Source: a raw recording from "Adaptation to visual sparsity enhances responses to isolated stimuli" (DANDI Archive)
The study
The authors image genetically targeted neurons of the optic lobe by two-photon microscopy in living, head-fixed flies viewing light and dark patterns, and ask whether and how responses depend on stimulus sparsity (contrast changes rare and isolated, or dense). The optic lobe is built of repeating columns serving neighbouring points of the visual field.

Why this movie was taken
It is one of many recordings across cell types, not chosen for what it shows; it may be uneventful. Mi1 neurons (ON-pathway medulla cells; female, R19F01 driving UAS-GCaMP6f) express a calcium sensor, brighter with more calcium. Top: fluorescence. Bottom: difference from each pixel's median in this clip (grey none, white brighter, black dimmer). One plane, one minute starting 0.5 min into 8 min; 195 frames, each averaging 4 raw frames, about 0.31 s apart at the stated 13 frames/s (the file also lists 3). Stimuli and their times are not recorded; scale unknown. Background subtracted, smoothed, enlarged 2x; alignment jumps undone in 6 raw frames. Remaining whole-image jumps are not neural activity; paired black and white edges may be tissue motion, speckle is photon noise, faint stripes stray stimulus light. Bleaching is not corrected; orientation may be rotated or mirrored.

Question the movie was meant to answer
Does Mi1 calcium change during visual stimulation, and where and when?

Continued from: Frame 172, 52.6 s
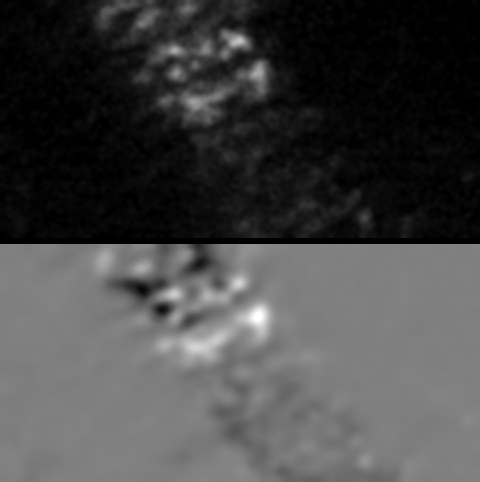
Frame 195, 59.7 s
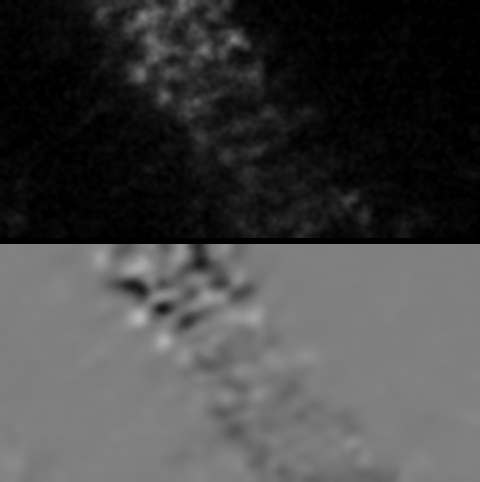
Mi1 calcium sweeps along the band once more at 55.7–56.3 s, starting at the far end. Those arbors brighten at 55.7 s while the middle columns are still near rest; the middle and ring-like columns surge at 56.0 s, and by 56.3 s the far end has dropped while the columns next to the bright group stay bright. The brain is displaced during the sweep, but nearly the same displaced view at 59.7 s shows these columns close to their medians, so calcium entry explains the surge better than movement. It comes about 12 s after the far-led transient at 43.7–44.0 s and repeats its order, as another ON edge in the sequence would produce. Interlocking edges hide how strongly the bright group itself takes part.

The same comparison supports a local rise at 52.6 s: arbors bordering the bright group shone then but are nearly at their medians at 59.7 s, although the views match only approximately.

Far-edge arbors brighten at 53.5–53.8 s and again at 56.9–57.2 s. Both gains follow directly on a brain displacement and fade over 1–2 s, as they did after earlier shifts, so settling tissue explains them better than local visual responses; movement-related activity is not excluded.

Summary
Mi1 relays light increments through the medulla, column by column. From other work, light quiets L1, which lifts glutamatergic inhibition from Mi1, with GABA receptors contributing to the ON response (PMC6845231); calcium enters its arbors, and it excites T4 motion detectors. Here, Mi1 arbors produced ten brief calcium transients, rising within about 0.3–0.6 s and mostly fading within about 1 s, separated by quieter seconds.

Each transient swept along the band. The bright group led and the far end lagged at 1.5–2.2, 13.5–14.2, 25.8–26.5, 38.2–38.8 and 50.5–50.8 s. The far end led and the bright group followed at 7.1–7.4, 19.4–19.7, 31.4–31.7, 43.7–44.3 and 55.7–56.3 s. The two orders alternated, with a lag along the band of about 0.25–0.5 s, and each order recurred about every 12.2 s. A few groups also responded alone, most clearly middle columns at 18.5 s. Brain shifts, notably near 4.9, 8, 11, 24, 35, 40.5, 48.6, 52.6 and 56 s, obscured some activity, especially in the bright group.

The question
Partly. Mi1 calcium clearly changes: broad rises in arbors that mostly keep their positions, with few matching dark edges, show it in nine of the ten transients. The tenth, at 55.7–56.3 s, occurs in a displaced brain but is supported by a similarly displaced, quiet view at 59.7 s. Location and order are also resolved: columns rise one after another, and the order reverses between successive transients.

The movie cannot show which stimulus caused each transient, its latency, or whether sparsity matters, because stimulus timing is missing. The regular recurrence makes visual drive likely but does not prove it; Mi1 in another fly of this dataset pulsed at a similar spacing, with its pattern also recurring at about 12.3 and 24.3 s, which favours a shared stimulus program.

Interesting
1. Sweeps in opposite directions alternate, about 5.5 and 6.8 s apart in turn. These could be ON edges crossing to and fro, or four directions of which two project each way along the band; a 24.3 s repeat fits about as well as 12.2 s, so these are not separated. Confident in the alternation and recurrence, less in the stimulus. Test: align faster recordings to stimulus logs and map each column's receptive field.

2. Small groups respond between the sweeps: middle columns at 18.5 and 27.7 s, and perhaps those bordering the bright group at 52.6 s. The 18.5 s response did not recur at 42.8 s. Some may be driven by sparse local contrast, others by spontaneous activity. Far-edge brightenings near 5.5, 11.7, 24.6, 35.7, 41.2, 49.2, 53.5 and 56.9 s each followed a brain shift and are probably settling tissue. Low to moderate confidence. Test: repeat identical sequences and compare with darkness.

3. A weak excess outlasts several transients on the middle columns' neurite flank (8.3, 15.7, 33.2 s), partly in the same arbors that responded alone at 18.5 s. It could reflect slower clearance or continued entry, but it is small at 44.9 s, and resting fluorescence fell by about a quarter over the minute in these columns, so bleaching and focus contribute. Low confidence. Test: volumetric imaging with a calcium-insensitive reference fluorophore.

